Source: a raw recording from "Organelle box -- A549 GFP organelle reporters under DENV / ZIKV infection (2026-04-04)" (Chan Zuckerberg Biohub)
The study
Live A549 human lung adenocarcinoma cells, each well carrying one GFP-tagged organelle marker, were imaged in 3D every 6 hours on a spinning-disk confocal, uninfected or after Dengue or Zika virus was added. The GOLGA2 line has two wells per condition, with 18 fields per condition.

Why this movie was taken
It is one field of many in a systematic collection, not chosen for what it shows and possibly uneventful. It comes from the Zika well B6. Left panel: GFP-tagged GOLGA2, a Golgi marker, as the archive's maximum projection, which may not span the whole cell depth; it is reduced in size and shown at gamma 0.7 with fixed contrast, and the brightest parts can saturate. Right panel: label-free phase of the same field, one plane. There are 5 frames, at 0, 6, 12, 18 and 24 h after the first; filming began an unspecified few hours after virus addition, and the dose is not given. Scale 0.352 µm per pixel. No channel reports which cells are infected. Cells can move, divide or detach unseen between frames. Bleaching, drift and focus were not corrected. Uninfected and Dengue fields exist for comparison.

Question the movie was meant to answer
Do the distribution and brightness of the Golgi marker, and the shape and number of cells, change over 24 h in a Zika-virus well, and if so, how?

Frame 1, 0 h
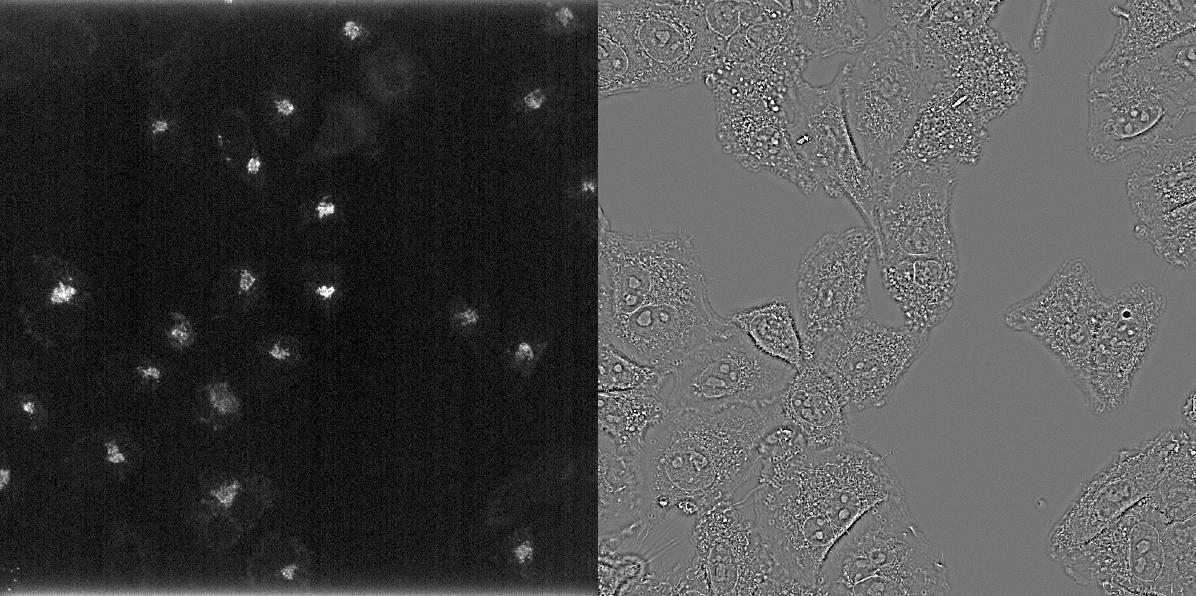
The Golgi in most of these A549 cells is still gathered into one compact body, as expected in interphase epithelial cells. GOLGA2 (GM130) is a matrix protein on the cis-Golgi face, where it helps tether vesicles arriving from the ER and link stacks into a ribbon. Dynein normally carries those membranes along microtubules toward the centrosome, and the GOLGA2 signal here fits that: typically one bright, lumpy cluster per cell, with short ribbon-like pieces resolved in the close-up.

Zika matters to this organelle because, from other work, the virus replicates on remodelled ER membranes, buds into the ER and passes through the Golgi, where furin matures its prM protein. The movie asks whether that traffic, or the stress and death that can follow, disperses or dims the Golgi and changes cell shape and number.

At this point, a few hours after virus addition, the cells lie flat in spread islands, with smooth nuclei and distinct nucleoli and no obvious wave of rounding. They are not uniform: one Golgi is broad and hazy, a few small puncta lie apart from any cluster, and some cells are crowded with granules or vesicles. With no infection reporter or earlier frame, these are probably ordinary variation in cell state, expression or depth, and serve as the baseline.

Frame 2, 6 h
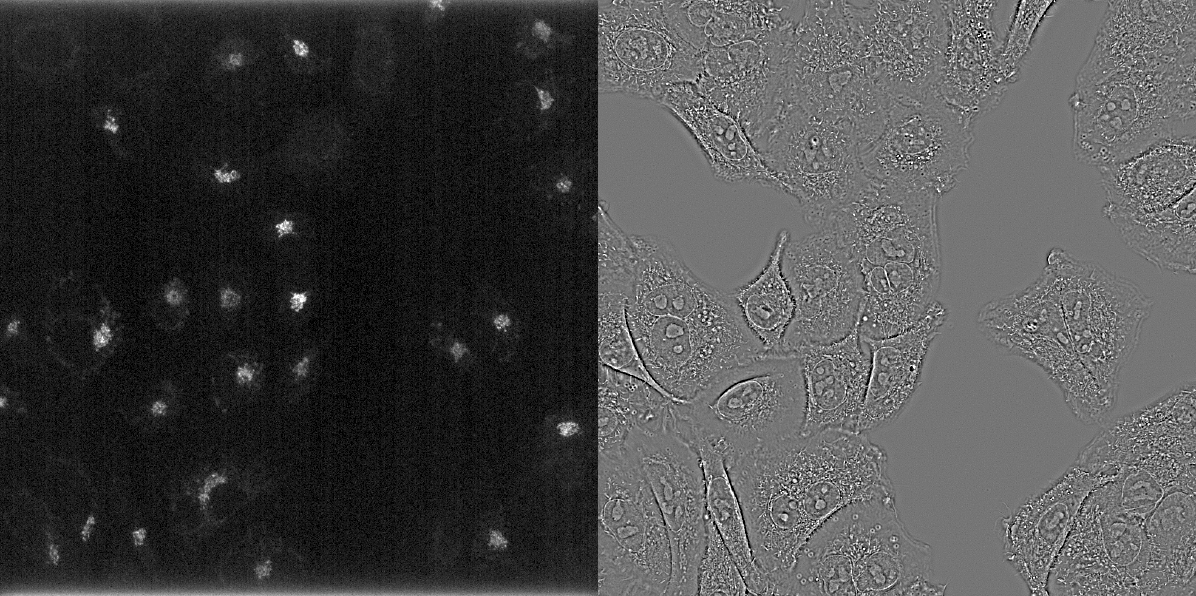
The Golgi holds together over these six hours while the cells move around it. Nearly nine in ten GOLGA2 clusters are still one joined piece, as at 0 h, so ribbon linking and microtubule-based positioning appear largely intact. They are somewhat dimmer: the typical peak falls by about a fifth, more than in uninfected fields (5 to 12%), though one bright central Golgi is unchanged. In the large cell area at the left with two nuclei, the cluster loses about a third of its signal, and faint puncta trace a wider arc around both nuclei. A weaker arc was already there at 0 h, and similar arcs occur in uninfected cells, so this need not be new fragmentation. The broad, hazy Golgi of 0 h has probably gathered into a compact cluster, showing that a loose Golgi can recover. Lower down, one Golgi is a curved ribbon along its nucleus, still continuous.

The islands are rearranging: cells shift, flatten and change neighbours, a small cell extends a thin process, and several narrow cells appear at lower left. Fewer cells look packed with vesicles, though focus could contribute. No wave of rounding or loss is visible. Any infection here is probably early or sparse, or has not yet disturbed Golgi structure.

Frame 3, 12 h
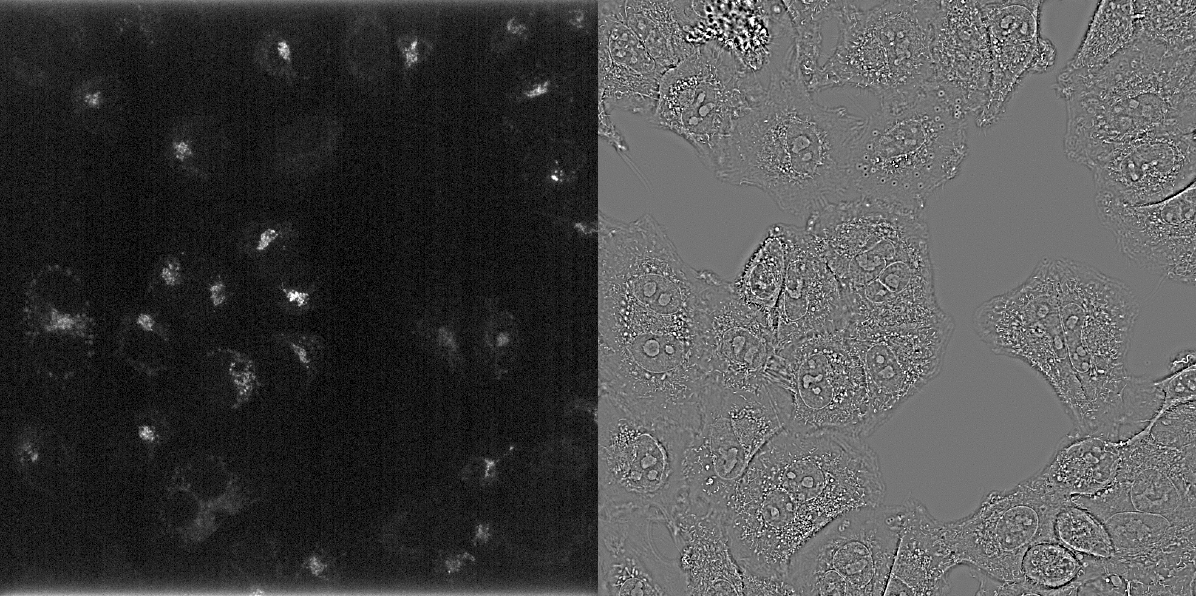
The Golgi now loosens in a minority of cells, while most keep a compact cluster: about four in ten GOLGA2 clusters are no longer one piece, against about one in ten before and 15 to 28% in uninfected fields at this time. The clearest change is in the large granular cell with two nuclei near the bottom: its curved ribbon gives way to a dim haze around the nuclei. Its peak falls by more than half but its total signal by only about a quarter, so much of the marker has spread rather than gone. Another cell, in the central island, holds its Golgi as a crescent of separate pieces beside the nucleus. In the left binucleate cell the main cluster sits between the nuclei, and the surrounding arc resolves into distinct puncta. These lie on refractile granules, so they may be mini-stacks among the granules or signal from the granules themselves; uninfected cells show similar overlap. Weakened stack linking or dynein transport could loosen the ribbons, through infection or stress. The pair in the isolated island also dims and blurs, where depth or focus may contribute.

One cell at the top is now a contracted, clumped body, probably dying. At lower right, two small, rounded neighbours with separate Golgi clusters are plausibly recent daughters. Loss remains isolated, and neither event identifies Zika as its cause.

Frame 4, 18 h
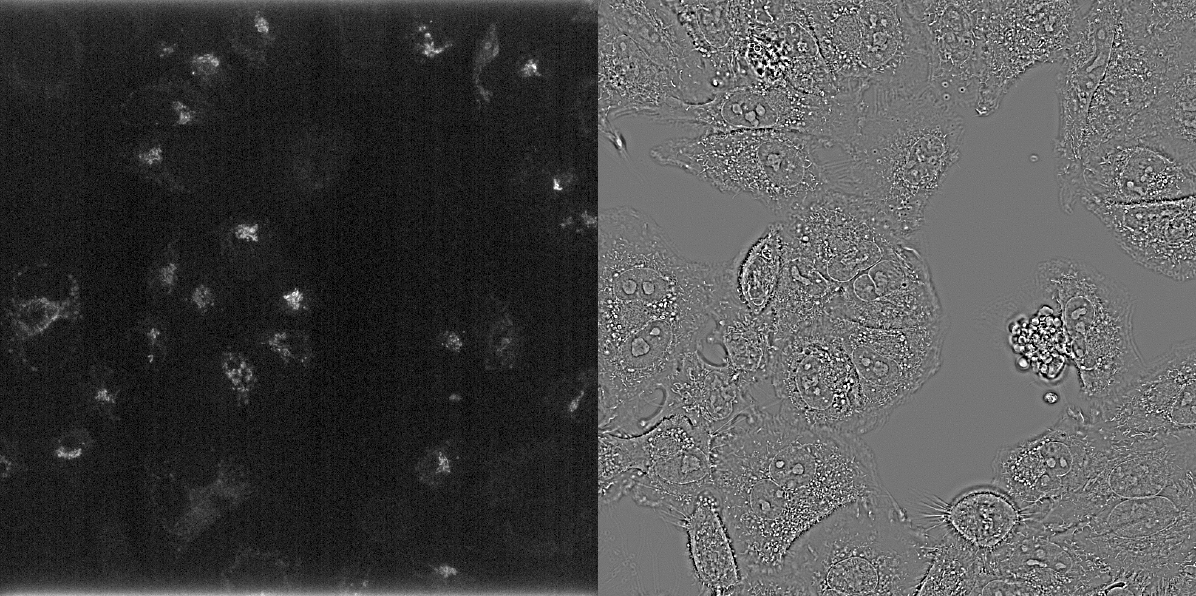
The Golgi loosens further, now in about half the cells, and one cell has died since 12 h. Fewer than half of GOLGA2 clusters remain a single piece, while in uninfected fields at this time 72 to 84% do. In the left binucleate cell, the cluster opens into a mesh framing a finely granular zone between the two nuclei, with puncta still among the granules around them. From other work, Zika gathers the ER into a ring-shaped viroplasm beside the nucleus, and the GM130-marked Golgi disperses over its surface or sits at its core (PMC8699624). This zone could be one, but no viral marker shows it. Nearby Golgi also spread into separate pieces, one as a broken ring, while two neighbours stay compact and bright. Weaker ribbon linking or dynein transport, from infection or cell stress, could also explain this mosaic. The lower binucleate cell's Golgi stays a dim haze, so that change persists.

In the isolated pair, one cell has collapsed into blebs, typical of apoptosis. GOLGA2 remains in the mass and in a detached fragment, suggesting Golgi membrane is partitioned into apoptotic bodies. Its partner stays flat, with a diffuse Golgi.

At lower right, a rounded cell held by retraction fibres shows no clear Golgi cluster and a band across its middle that could be aligned chromosomes. That fits mitosis, when the Golgi disperses, though detachment is possible. The small rounded pair seen there earlier is no longer distinct; its cells may have respread.

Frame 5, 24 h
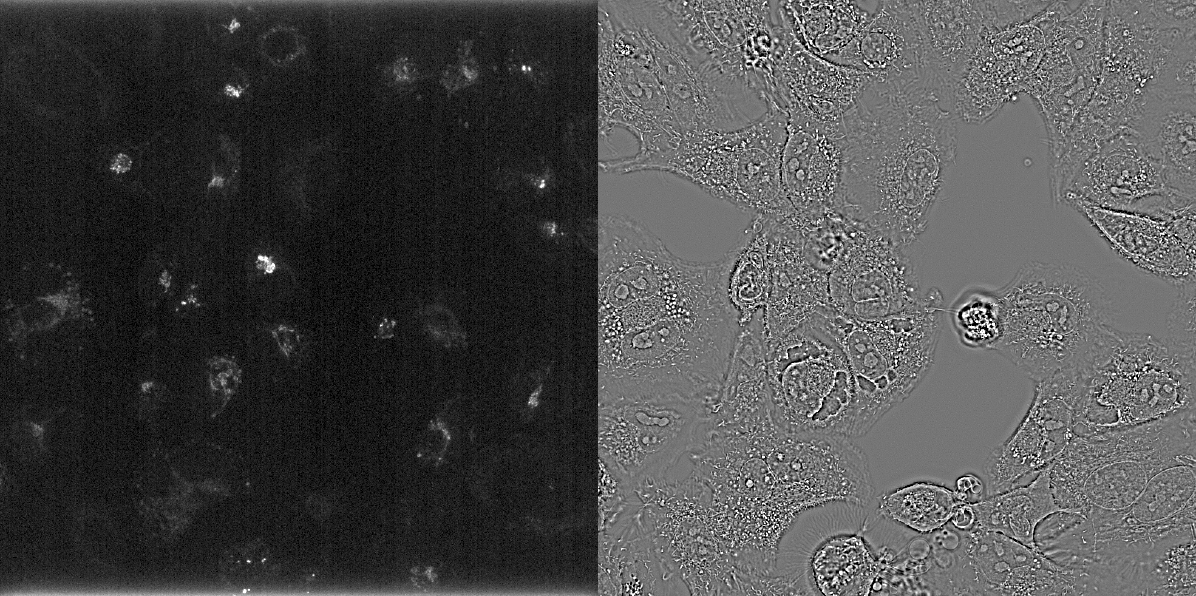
Three cells now contain large, clear cytoplasmic vacuoles, the strongest sign of damage so far. In two adjoining cells of the central island they curve around the nucleus, and both had already opened their Golgi into loose pieces at 18 h. GOLGA2 now forms a mesh in one and a thin perinuclear arc in the other. A third vacuolated cell, at right, keeps a narrower, brighter Golgi, so dispersal is not required. From other work, Zika can swell the ER into such vacuoles (PMC6971992); stress or cell-in-cell uptake could also explain them.

The left binucleate cell's Golgi dims further among its puncta, and a cell near the top now holds GOLGA2 as a faint ring around its nucleus, while a central neighbour stays compact and bright. The apoptotic cell condenses but retains GOLGA2 puncta. Near the bottom, a granular rounded cell has scattered puncta and blebs beside it, probably dying. Where the rounded cell stood at 18 h, no clear daughter pair appears; close by, a contracted cell with round blebs at its tip has almost no GOLGA2 signal, perhaps the same cell failing.

Over 24 h the share of Golgi in one piece falls from about nine in ten to four in ten, while in three uninfected fields it stays near eight in ten. Those fields show no comparable vacuoles and gain Golgi clusters; this one gains none, although its cells spread over more of the surface. Damage is thus associated with the Zika well, but which cells are infected remains unknown.

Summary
The Golgi ribbon depends on matrix proteins such as GOLGA2 to link its stacks and on dynein to gather them near the centrosome. At 0 and 6 h about nine in ten cells keep that arrangement, one compact cluster each, while the islands spread and exchange neighbours. By 12 h a minority loosen it: the lower binucleate cell's ribbon becomes a dim haze, a central-island cell holds separate pieces, and the left binucleate cell has puncta among the granules around its nuclei. At 18 h about half are loosened, and one cell of the isolated pair collapses into blebs, probably by apoptosis, with GOLGA2 still inside. At 24 h only about four in ten Golgi are one piece. Large clear vacuoles fill two adjoining cells with loosened Golgi and a third whose Golgi is narrower and brighter. The apoptotic cell has condensed further, a granular, rounded cell is probably dying, and another contracted cell carries blebs. Other cells stay flat, some with compact Golgi. Weakened stack linking or transport could explain the loosening. From other work, Zika infection spreads GM130 out of its compact body (PMC8648732) and draws Golgi onto the ER-derived viroplasm (PMC8699624).

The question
Yes for distribution and shape, less clearly for brightness and number. Golgi in one piece fall from 91% to 41%; in three uninfected fields 79 to 87% become 78 to 84%. Two other Zika fields also end more broken, at 17 and 50%. Dimming alone does not produce this. Signal per Golgi falls by about a third, but it does so in uninfected fields too, so a Zika-specific loss of the protein is not shown. Shape changes through isolated rounding and blebbing (12 to 24 h) and vacuolation (24 h), with no comparable vacuoles in the uninfected fields at 24 h. Golgi clusters number 22 at both ends, while each uninfected field gains a third or more; death, fewer divisions or movement across the edges could explain that, and one other Zika field still gains. The contrast points to the Zika wells, but fields of one well are not independent and no reporter shows which cells are infected.

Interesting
1. Two adjoining cells loosened their Golgi before large vacuoles appeared at 24 h. Golgi disruption might precede ER swelling, but the third cell's compact Golgi argues against a fixed order. One of the two probably also had a hazy Golgi at 0 h that gathered by 6 h, so loosening can reverse. The sequence is clear, its cause uncertain. Hourly imaging with an ER marker, then staining for Zika envelope protein and endolysosomal markers, would test it.

2. The lower binucleate cell loses its cluster by 12 h yet stays spread through 24 h, so a dispersed Golgi need not mean prompt death. I am fairly sure of the dispersal, less of its mechanism. Staining for a trans-Golgi marker, microtubules and viral antigen would separate true Golgi scattering from GOLGA2 release.

3. The clumped body at the top (12 h) appears smaller among living cells at 18 and 24 h, about half its area by the end. Neighbours may be engulfing a dying cell, but shedding or movement could look the same; confidence is low. Labelled membranes, a pH-sensitive dye and faster 3D imaging would show uptake.

